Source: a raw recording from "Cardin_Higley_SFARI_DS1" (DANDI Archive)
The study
MeCP2 regulates gene expression; its loss causes Rett syndrome and its excess causes MECP2 duplication syndrome. The authors used widefield calcium imaging to compare large-scale neocortical activity in awake, head-fixed control, MeCP2 knock-down and MeCP2 overexpression mice.

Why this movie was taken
It is one excerpt of many recordings, not chosen for its content. Mouse 11, male, CRISPR MeCP2 knock-down; no stimulus is listed. Dorsal neocortex, both hemispheres from above; orientation may be rotated or mirrored. GCaMP brightens with pooled neural activity; the authors corrected for blood flow. Left: fluorescence. Right: dF/F against each pixel's clip mean, -3.9% (black) to +4.7% (white), so grey levels are relative to this clip. Midline and rear-vein changes are likely residual blood signal; mottling is noise. 200 frames, 0 to 59.7 s, about 0.3 s apart, each averaging 3 raw frames, spatially subsampled, smoothed and enlarged. No motion or bleaching correction was added. Scale not recorded. Wheel running (2 s means): about 8-28 s (peak 33 cm/s at 12-14 s) and 34-46 s; otherwise 0. Face movement (0-100) is 9-20 in the first 10 s, 19-23 at 30-36 s and 33-52 from 46 s.

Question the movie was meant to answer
How does cortical fluorescence vary across space and time, and does it change with running or face movement?

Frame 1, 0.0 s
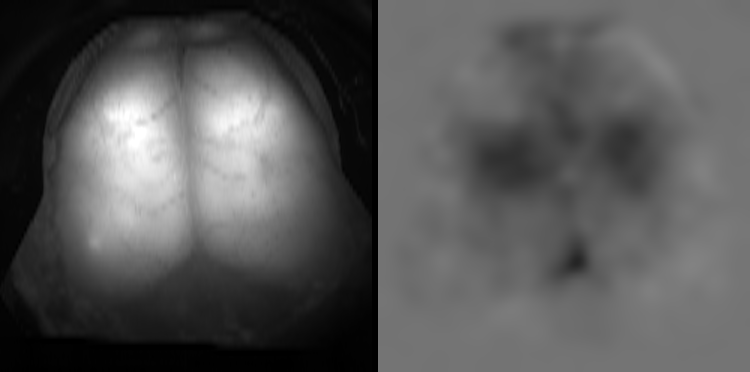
The dorsal neocortex of an awake mouse lies in view, its two hemispheres split by the midline sinus and narrowing toward what are probably the olfactory bulbs; the large rear vein lies at the opposite end. Motor areas should lie toward the front, somatosensory areas further back and to the side, retrosplenial cortex along the midline and visual cortex at the rear. When neurons fire, calcium enters and GCaMP brightens, so each patch pools many cell bodies and much neuropil. Callosal axons and shared thalamic and neuromodulatory input normally keep matching areas of the hemispheres in step, and in other mice running and arousal raise activity widely. Here MeCP2, a chromatin protein that tunes neuronal gene expression, is knocked down; one animal cannot show what that changes.

The mouse is not running, and the cortex is in a relatively quiet state: paired central patches, probably limb and trunk sensorimotor cortex, sit below their clip average, while lateral and posterior cortex is close to it. Low limb-related drive at rest would explain this, though one frame could also catch a brief trough. The bright raw fluorescence in these regions reflects indicator level and illumination as well as activity. The dark spot at the rear vein is probably residual blood signal.

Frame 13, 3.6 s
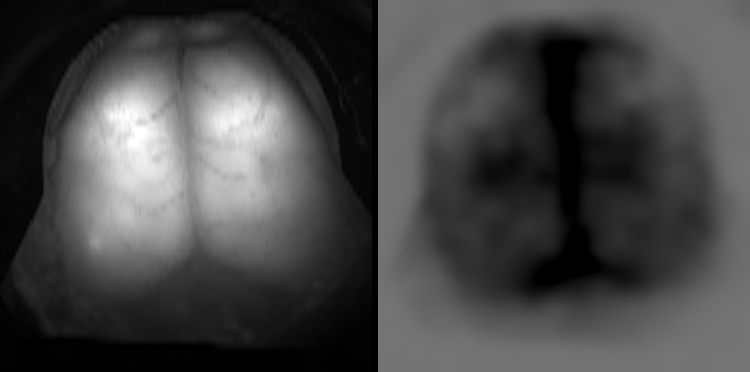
The resting cortex does not hold a steady level: both hemispheres dip together at about 0.6-1.2 s, return near their clip average by 1.8-2.4 s, then fall again, with almost the whole dorsal cortex low at 3.6 s. Neurons across many areas may be falling quiet together, as shared thalamic and neuromodulatory input produces in other resting mice. However, the midline sinus and rear vein darken most and largely track these dips. Residual blood volume, pulsation or slight brain movement could therefore explain much of the global drop, and I would not read its full depth as lost firing.

The regional pattern is more telling. The paired central patches stay below neighbouring cortex throughout, making a single momentary trough less likely and supporting weak limb and trunk sensorimotor drive while the mouse is not running. Anterolateral cortex instead rises slightly above average on both sides at 1.8 s, perhaps with small face or whisker movements, before fading.

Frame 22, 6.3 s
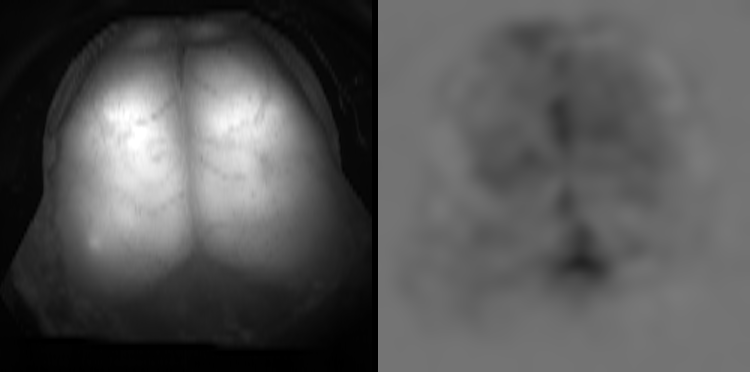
The cortex leaves its low state over about a second, and the mouse is still not running. Both hemispheres stay low until 4.8 s, with the paired central patches lowest and anterolateral cortex least depressed. By 5.4 s lateral and posterior cortex has returned close to its clip average and the central patches have nearly merged with their surroundings, while frontal cortex lags. By 6.3 s most areas sit only slightly below average.

This recovery probably includes real neural activity, because at 5.4 s the rear vein is still strongly dark while the cortex around it has risen, and at 4.5 s the vein dark spot had shrunk while the cortex was still low. That weakens my earlier reading that the dips largely follow the vessels, though residual blood signal may still contribute.

A shared thalamic or neuromodulatory upswing could lift both hemispheres like this. It precedes running at about 8 s, but the link is a guess, since similar returns occurred earlier at rest.

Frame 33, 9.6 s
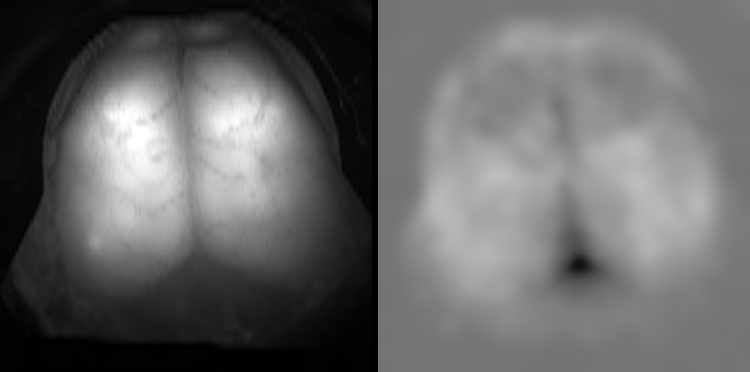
The cortex moves into a widespread active state as the mouse starts running, at about 8-10 s. Until 8.4 s both hemispheres stay at or below their clip average. Lateral cortex then rises on both sides by 9.0 s, and by 9.6 s central, posterior and lateral areas, probably limb sensorimotor, visual and neighbouring somatosensory cortex, have all climbed to about 2% above average together, while two paired frontal patches, probably motor cortex, lag near it. In other mice, noradrenergic and cholinergic axons across dorsal cortex become more active around walking and whisking (PMC10238096), and visual and limb feedback add to this; any of these could act here.

Before this rise, the midline sinus and rear vein darken sharply, peaking at 8.1-8.4 s. That is probably residual blood signal or brain movement as the body starts moving, so I would not read the accompanying cortical dip as silencing. The later rise is regionally patterned and continues while the rear vein is still dark, favouring neural activity, although vascular rebound may add to it. The wheel averages only 2 cm/s over 8-10 s, so the cortex rises close to the first steps, but 2 s averages cannot show whether cortex or legs led.

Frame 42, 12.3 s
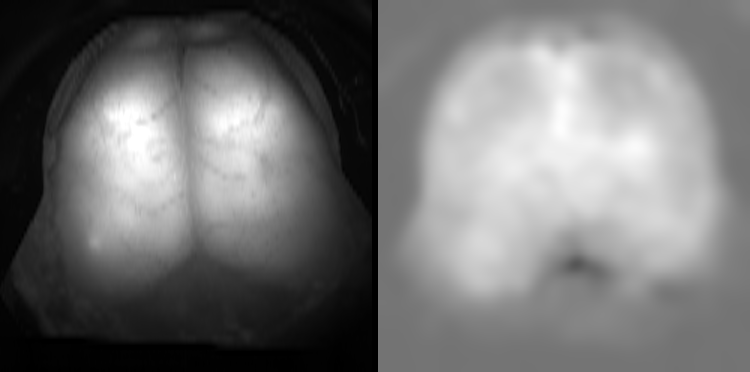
The running mouse's cortex stays above its clip average in two surges, and the areas that were quietest at rest now lead. By 10.2 s the paired central patches, probably limb and trunk sensorimotor cortex, are the most active areas on both sides, and they still stand out at 10.5 s. This reversal supports my earlier reading of weak limb drive at rest: stepping probably now brings in touch and proprioceptive input plus motor-related signals. The patches are not perfect mirror images, but 0.3 s frames are too slow to resolve strides.

Activity appears to sag at 10.8-11.4 s, then rises broadly by 12.3 s, with frontal, probably motor, cortex joining more strongly as running nears its fastest. Sustained arousal could explain the spread. However, the midline sinus darkens during the sag and its frontal part turns bright at 12.3 s, so residual blood signal or brain movement probably exaggerates both swings. I would not read that bright midline strip as medial frontal firing.

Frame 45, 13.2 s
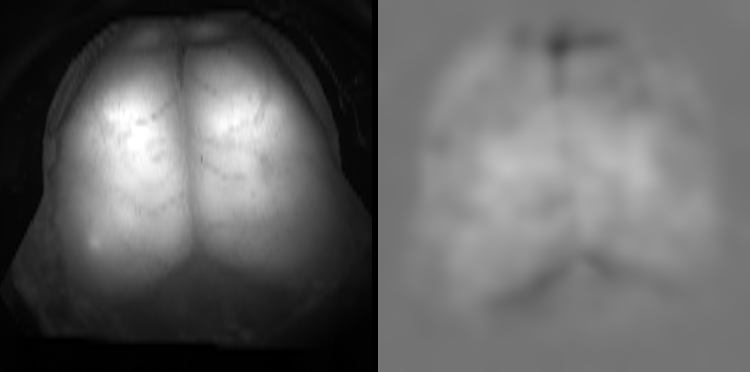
The running cortex reaches its strongest shared surge so far at 12.6 s, then loses most of it within about 0.6 s, though the mouse is in its fastest 2 s running period. Sensorimotor, lateral and posterior areas peak together on both sides. By 13.2 s lateral and frontal cortex is close to its clip average, so activity does not simply follow speed; brief bursts of shared thalamic or neuromodulatory drive probably ride on the aroused state.

The paired central patches fall too but remain the most elevated areas, which fits continued limb input and motor-related signals during stepping.

Falling calcium probably accounts for part of this drop, but its speed is near what slower GCaMP variants allow. The frontal midline sinus swings from bright to dark, and the veins along the rear edge darken by 13.2 s, so residual blood signal or brain movement probably steepens the fall. That reversal supports discounting the earlier bright midline strip as neural firing.

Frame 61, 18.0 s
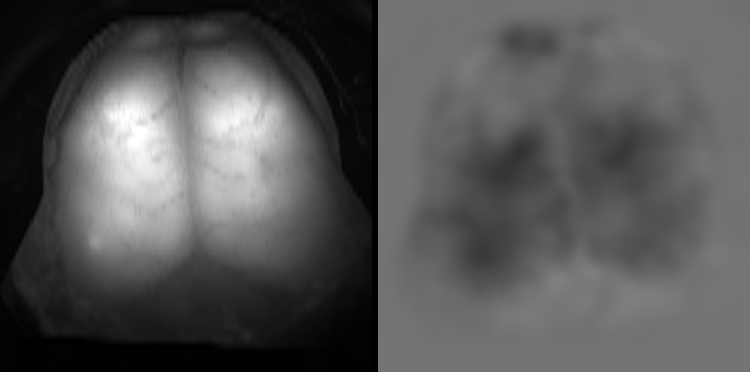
The running cortex stays moderately active until about 16.5 s, then drops into a low state by 18.0 s, although the mouse keeps running. The paired central patches, probably limb and trunk sensorimotor cortex, remain raised on both sides until 16.5 s. Frontal cortex falls first, by 17.1 s, while central and posterior areas of one hemisphere are still slightly raised. By 18.0 s the central patches and posterior cortex are well below average, while frontal cortex has partly recovered.

Shared thalamic or neuromodulatory drive may have lapsed, or limb-related input weakened as running slowed from its peak. The midline and rear vein are not dark at 18.0 s, so large-vessel signal alone explains this drop poorly; a delayed rise in tissue blood volume, incompletely corrected, could still contribute. The bright midline and reversing rear vein at 14.1-16.5 s are probably vascular or motion effects.

Low central patches during running weaken my earlier view that they mark missing limb drive at rest.

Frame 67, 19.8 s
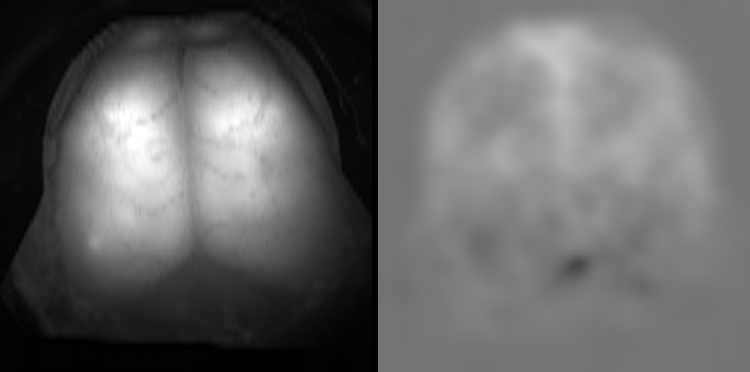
The cortex climbs out of its low state in about a second while the mouse is still running, and the areas recover in sequence. At 18.3 s nearly the whole dorsal surface is low, with the paired central patches lowest. Posterior and central cortex returns first, by 18.6-18.9 s, while frontal cortex lags. The central patches, probably limb and trunk sensorimotor cortex, then lead on both sides at 19.2 s. By 19.8 s frontal and anterolateral cortex has risen to join them, while the central patches stay raised and posterior cortex has slipped back close to its clip average.

Shared thalamic or neuromodulatory drive probably returned, with limb input adding the central peak as the wheel speeds up again. The later forward spread could reflect motor or face-related activity, or a wave crossing the cortex. The central patches thus swing from lowest to highest during one run, so they follow brief fluctuations more than running itself.

Bright streaks along the anterolateral edges at 18.6 s suggest movement, and the midline and rear vein swing sharply afterward, so I trust the bright frontal midline at 19.8 s least.

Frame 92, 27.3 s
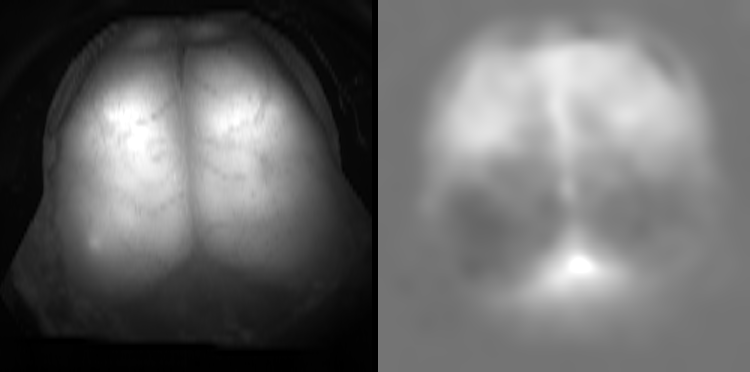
The running mouse's cortex shifts from shared activity to a front-back split as running dies away. Both hemispheres rise broadly by 21.0 s, drift back close to their clip average by about 23 s, and rise again more modestly at 24.0-25.5 s. The central patches, probably limb sensorimotor cortex, stand above the rest at 22.2-23.4 s, then favour one hemisphere at 24.9 s and the other at 26.1 s. Uneven limb input could cause this, but the sampled moments cannot show stride-by-stride alternation.

By 27.3 s frontal and anterolateral cortex, probably motor and forelimb or face areas, is raised by about 3% on both sides, while posterolateral cortex, probably visual and neighbouring sensory areas, is at or slightly below average. The wheel has slowed from about 15 to a mean of 5 cm/s over 26-28 s, so motor activity for stopping or changing posture could drive this; in other freely stopping mice, the most anterior secondary motor cortex brightens further as walking ends (PMC10120783). Face movement is another candidate. The bright midline and rear vein and a dark anterolateral edge streak suggest blood signal or brain movement exaggerates the split.

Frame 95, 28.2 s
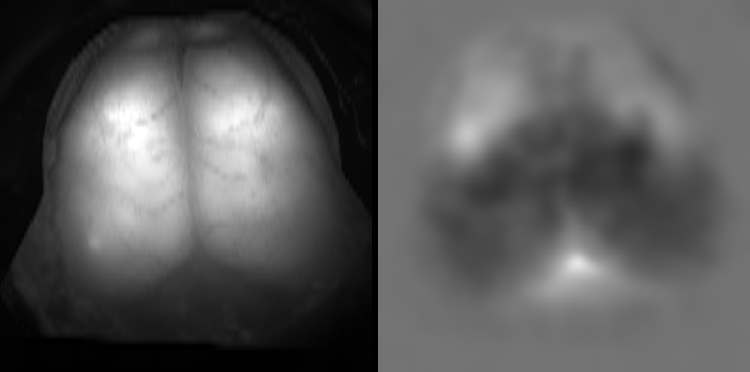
As running ends, at about 28 s, anterolateral cortex fires a brief burst on both sides while the rest of the dorsal cortex sinks into a low state. The burst peaks at 27.6 s, more strongly in one hemisphere, then shrinks by 27.9 s toward the rear lateral end of each patch, and at 28.2 s only about half of it survives in the stronger hemisphere and less in the other. These areas probably serve forelimb, face or mouth. Face movement averages 34 over 26-28 s, higher than at any earlier time in the clip, so a face or mouth action is plausible; bracing, a posture change or grooming are not excluded, since no body part is in view.

Central and posterior cortex falls steadily over the same second, with the central, probably limb sensorimotor, areas lowest by 28.2 s. Loss of stepping input and waning arousal would fit, but a similar drop occurred mid-run, and blood volume lagging behind running could deepen it.

The midline fades while the lateral focus persists, the rear vein stays bright as the cortex darkens, and the surface vessels show no matching sideways shift, so the front-back split looks more neural than I suggested at 27.3 s.

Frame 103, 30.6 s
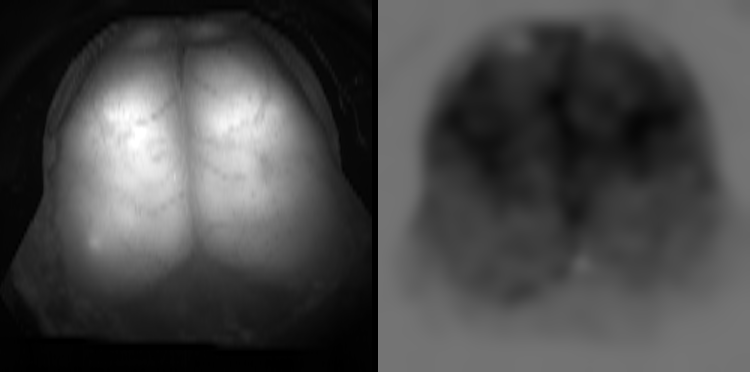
The cortex settles into a deep low state in the two seconds after running ends, and the low then spreads forward. The paired central patches, probably limb and trunk sensorimotor cortex, fall furthest, reaching about 3.5% below average at 28.8-29.4 s, while the anterolateral burst dwindles to a trace on both sides and that cortex drops below average too. Loss of stepping input and waning arousal probably both contribute, since lateral and posterior cortex is low as well. The matching low at rest before the run revives the limb-drive idea, although the mid-run drop shows it is not the whole cause.

By 30.3 s the central patches have partly recovered and nearly merge with their surroundings. Anterolateral and central cortex then drop together by 30.6 s, leaving posterior cortex least depressed and reversing the split seen at 27.3 s. Face movement averages 43 over 28-30 s, so it outlasts the burst, and fading face drive alone explains the early fall poorly. The midline sinus darkens too, so blood signal or brain movement may deepen the frontal fall. Delayed blood-volume changes after running could also lower the whole surface.

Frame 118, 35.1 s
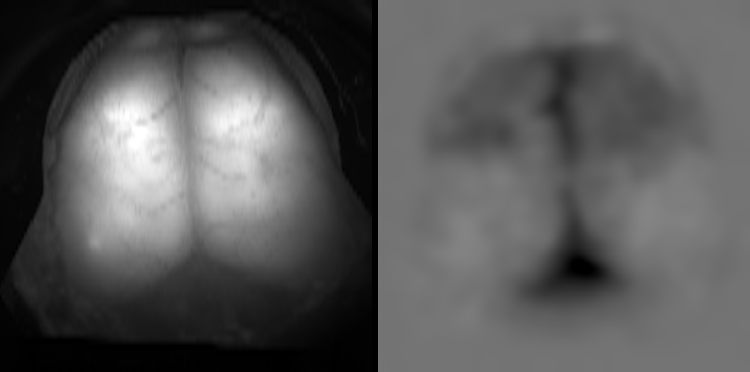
The cortex climbs out of its post-run low from back to front, and a second run begins at about 34 s with the frontal half still subdued. At 31.2-32.1 s paired central-to-anterolateral patches, probably limb and neighbouring sensorimotor cortex, are lowest on both sides, still about 3.5% below average. Posterior cortex has recovered to about 1% below by 32.1 s and nears its clip average by 33.0 s, when the patches have made up only about half of their deficit. The midline is not selectively dark at 31.2-32.1 s, so sinus signal explains the frontal low less well than I suggested at 30.6 s; weak motor or limb drive is more likely, though tissue blood volume could contribute.

By 35.1 s posterior and posterolateral cortex, probably visual and neighbouring sensory areas, is slightly raised while frontal cortex stays low. As at the first run, frontal areas lag, consistent with arousal or visual feedback acting first on rear cortex, but recovery had started before running. The midline and rear vein darken sharply at 33.3-33.9 s, again around run onset, probably from blood signal or bracing-related brain movement.

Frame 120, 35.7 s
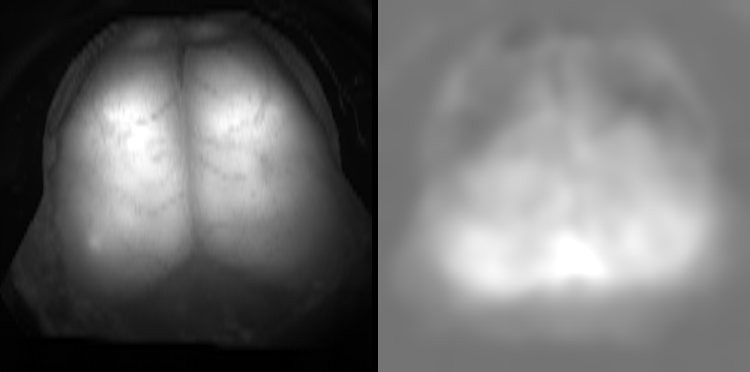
Early in the second run, posterior cortex surges into strong activity on both sides while frontal cortex lags. Posterior and lateral areas are only slightly raised at 35.4 s. Most of the rise comes by 35.7 s, strongest in paired posterolateral cortex, probably visual, at about 3.6%, and weaker in central, probably limb sensorimotor, cortex at about 2.4%. Anterolateral frontal patches stay near their clip average on both sides. Arousal and visual feedback from running probably drive this, and one frame is fast enough to be a synchronous burst of firing. Frontal cortex also lagged at the first run, so a rear-before-front order at run onset is more plausible, but there central and posterior cortex rose together, so a posterior lead is seen only here.

The rear vein swings from very dark through neutral to the brightest spot, so blood signal or brain movement probably inflates the surge, especially near the midline. Posterolateral cortex forms its own peaks, only slightly brighter than the cortex between them and the vein, but their rise had begun while the vein was dark, favouring a neural contribution.

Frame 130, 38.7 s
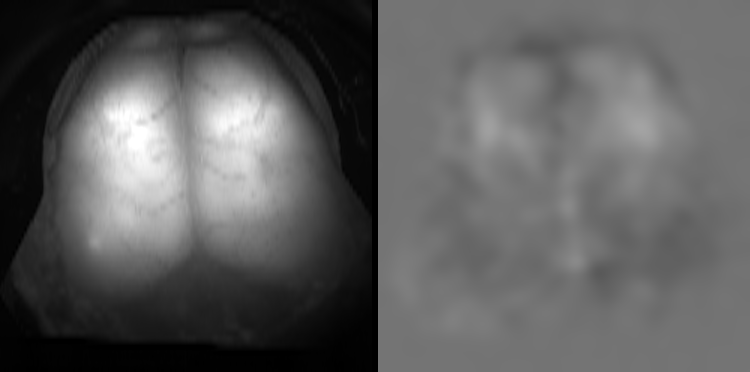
During the second run, the strongest activity passes from posterior cortex to the paired central patches, then to anterolateral frontal cortex, and most of the cortex falls back to near its clip average as the mouse slows but keeps running. The posterior surge weakens by 36.3 s but stays raised on both sides although the rear vein has lost its brightness, supporting a neural contribution to that surge. The central patches, probably limb and trunk sensorimotor cortex, lead from 36.6 s, peak at about 4% at 37.5 s and fade by 38.4 s. Arousal or visual feedback followed by stepping-related input would fit this order, as would a spreading cortical wave. The first run showed no such handover: central and posterior cortex rose together there.

By 38.4 s anterolateral frontal cortex, low earlier in this run, is the most raised on both sides, and at 38.7 s it is still modestly raised while posterior cortex is slightly below average. The wheel slows from a mean of 17 to 8 cm/s over these seconds, so motor drive for slowing, or face movement, could contribute. The midline and rear vein lose their strong brightness by 38.7 s, so residual blood signal or brain movement probably exaggerates the overall fall, but less readily explains the front-back reversal.

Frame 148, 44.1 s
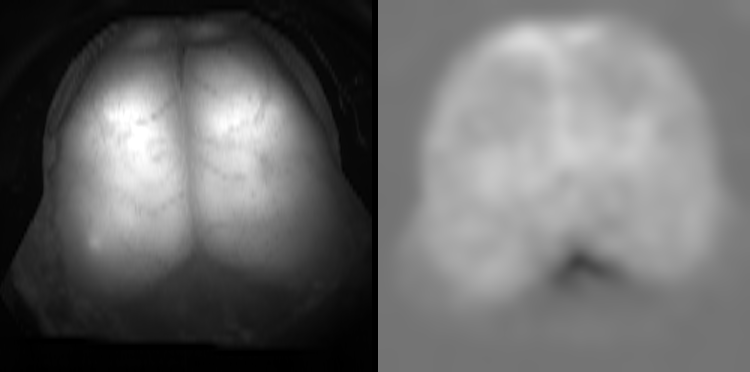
The running cortex briefly loses its frontal activity, idles near its clip average, then builds over about three seconds into a broad active state before the second run ends at about 46 s. By 39.6 s anterolateral frontal cortex has dropped well below average on both sides, more deeply in one hemisphere, so the forward shift at 38.7 s was short-lived. Central and posterior cortex stays closer to average. At 40-42 s the mouse reaches this run's fastest 2 s mean, 24 cm/s, yet most areas stay within about 1% of average, so cortical level again does not simply follow speed.

The paired central patches, probably limb and trunk sensorimotor cortex, lead the rise at 42.3-43.2 s, and by 44.1 s nearly all areas are raised by about 2%, while running slows. Stepping input could sustain the central lead, while growing arousal probably lifts the rest; strong face movement is reported from 46 s, but a link is a guess.

This slow, nearly uniform rise could include tissue blood volume. The rear vein is darkest at 42.3-42.9 s, when the cortex is already rising, and recovers by 43.5 s while the cortex keeps climbing, so rear-vein signal alone explains the rise poorly; the frontal midline stays bright throughout and is less informative.

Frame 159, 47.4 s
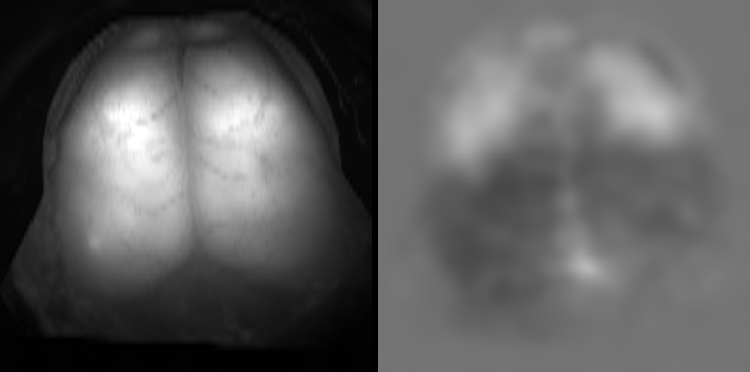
As the second run ends, at about 46 s, anterolateral cortex bursts on both sides while the rest of the dorsal cortex falls quiet, repeating the pattern at the end of the first run. Activity first sags at 44.7-45.0 s, then central and posterior areas recover by 45.3 s with frontal cortex lagging, and nearly all areas are strongly raised at 46.2 s. The burst begins by 46.5 s and dominates at 46.8 s, stronger in the hemisphere that had the weaker burst at the first stop, while central and posterior cortex has dropped toward its clip average; by 47.4 s those areas are below it while the anterolateral patches persist more weakly.

Loss of stepping input and waning arousal could quiet the rear areas. Face movement averages 49 over 46-48 s, which fits face, mouth or forelimb drive to the anterolateral areas, but bracing or a posture change as running stops remains possible. The swapped dominance suggests that the two stops involve differently lateralised actions.

Residual blood signal or brain movement probably explains the rear vein's dark-to-bright swing and may inflate the 45.6 s rise. The vein stays bright as the cortex falls, so it explains the split poorly.

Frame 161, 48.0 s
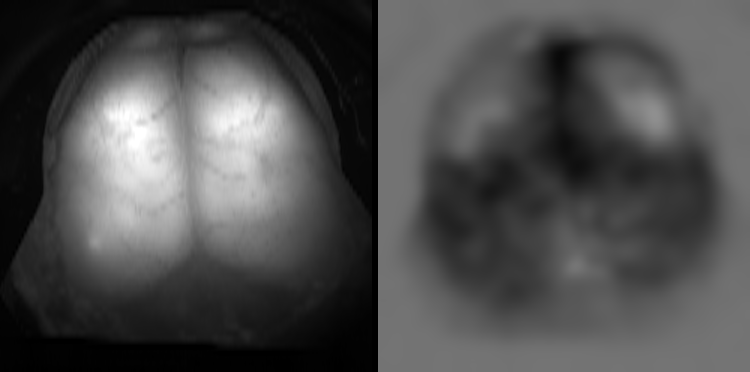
The cortex sinks further into its post-run low while the anterolateral burst shrinks on both sides, leaving its rear lateral parts most active, as after the first run. One hemisphere keeps the stronger focus at 48.0 s; the other retains only a faint band. Central and lateral cortex, probably limb and neighbouring somatosensory areas, drops well below its clip average, mostly between 47.7 and 48.0 s. Lost stepping input and waning locomotor arousal probably contribute, as could blood volume lagging behind running.

Face movement averages 49 over 46-48 s, so vigorous face movement does not keep the whole dorsal cortex raised here. It could still sustain the anterolateral foci through face, mouth or forelimb drive; a 2 s average cannot show whether those foci fade because the movement itself is fading.

The frontal midline turns very dark by 48.0 s and a dark rim appears along the front edge of one hemisphere, so residual blood signal or brain movement probably deepens the last step. I would not read that strip as silenced medial frontal neurons.

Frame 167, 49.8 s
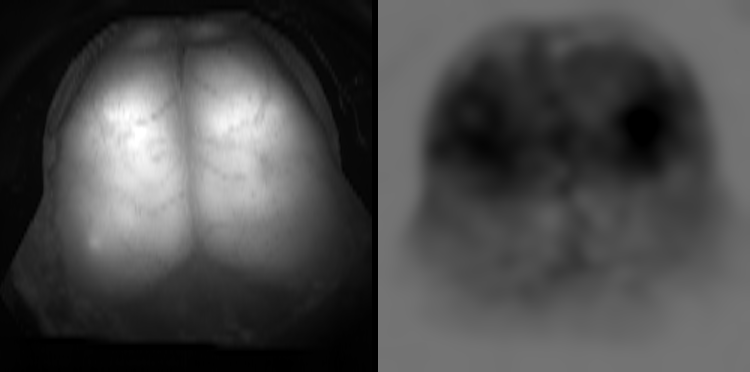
The anterolateral burst ends on both sides, and the same areas join the central patches as the quietest cortex while posterior cortex recovers. Posterior and central cortex is still low at 48.3 s. By 48.6 s the burst has faded into its surroundings; by 49.8 s posterior cortex is only modestly below its clip average, whereas the central patches, after a brief lift, are again about 3.3% below. The hemisphere with the stronger burst develops a compact low focus at nearly the same site from 49.2 s, deepening through 49.8 s; the other side shows a broader low that reaches back into central cortex.

Face movement drops from a mean of 49 over 46-48 s to 33 over 48-50 s, so withdrawn face, mouth or forelimb drive is a simple explanation for the burst's end. Local inhibition or cellular adaptation could also silence these neurons after strong firing. Equally, local vessels may dilate after the burst: in other awake mice blood volume lags neural activity by 1-2 s (PMC7758068), and incompletely corrected absorption would darken the same spot, although this low is still deepening 3 s after the burst's peak. The frontal midline stops being selectively dark by 49.5 s while the foci deepen, so sinus signal explains them poorly.

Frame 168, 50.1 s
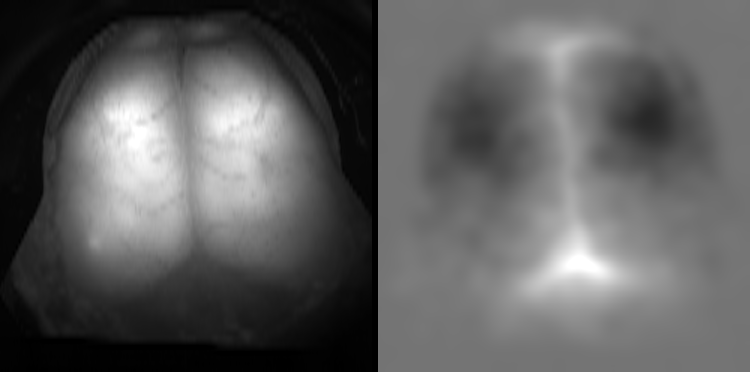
The dorsal cortex rises toward its clip average in a single 0.3 s step, but much of this step is probably vascular rather than a burst of firing. The brightest change follows the midline sinus, its frontal branches and especially the rear venous junction, which contain no GCaMP-expressing neurons. A sudden drop in venous blood volume, imperfect blood correction or slight brain movement during the strong face movement could produce it, and could also lift the neighbouring cortex. Posterior areas had been slowly recovering, so some of their return to average may still be neural; central cortex was still deeply low one frame earlier, so its 2% jump is harder to trust.

The anterolateral lows become shallower but stay in place on both sides, still deeper in the hemisphere that had the stronger burst. Their survival through this large vessel swing supports local cortex rather than the sinus as their source. It does not separate neuronal quieting from absorption by dilated local vessels after the burst.

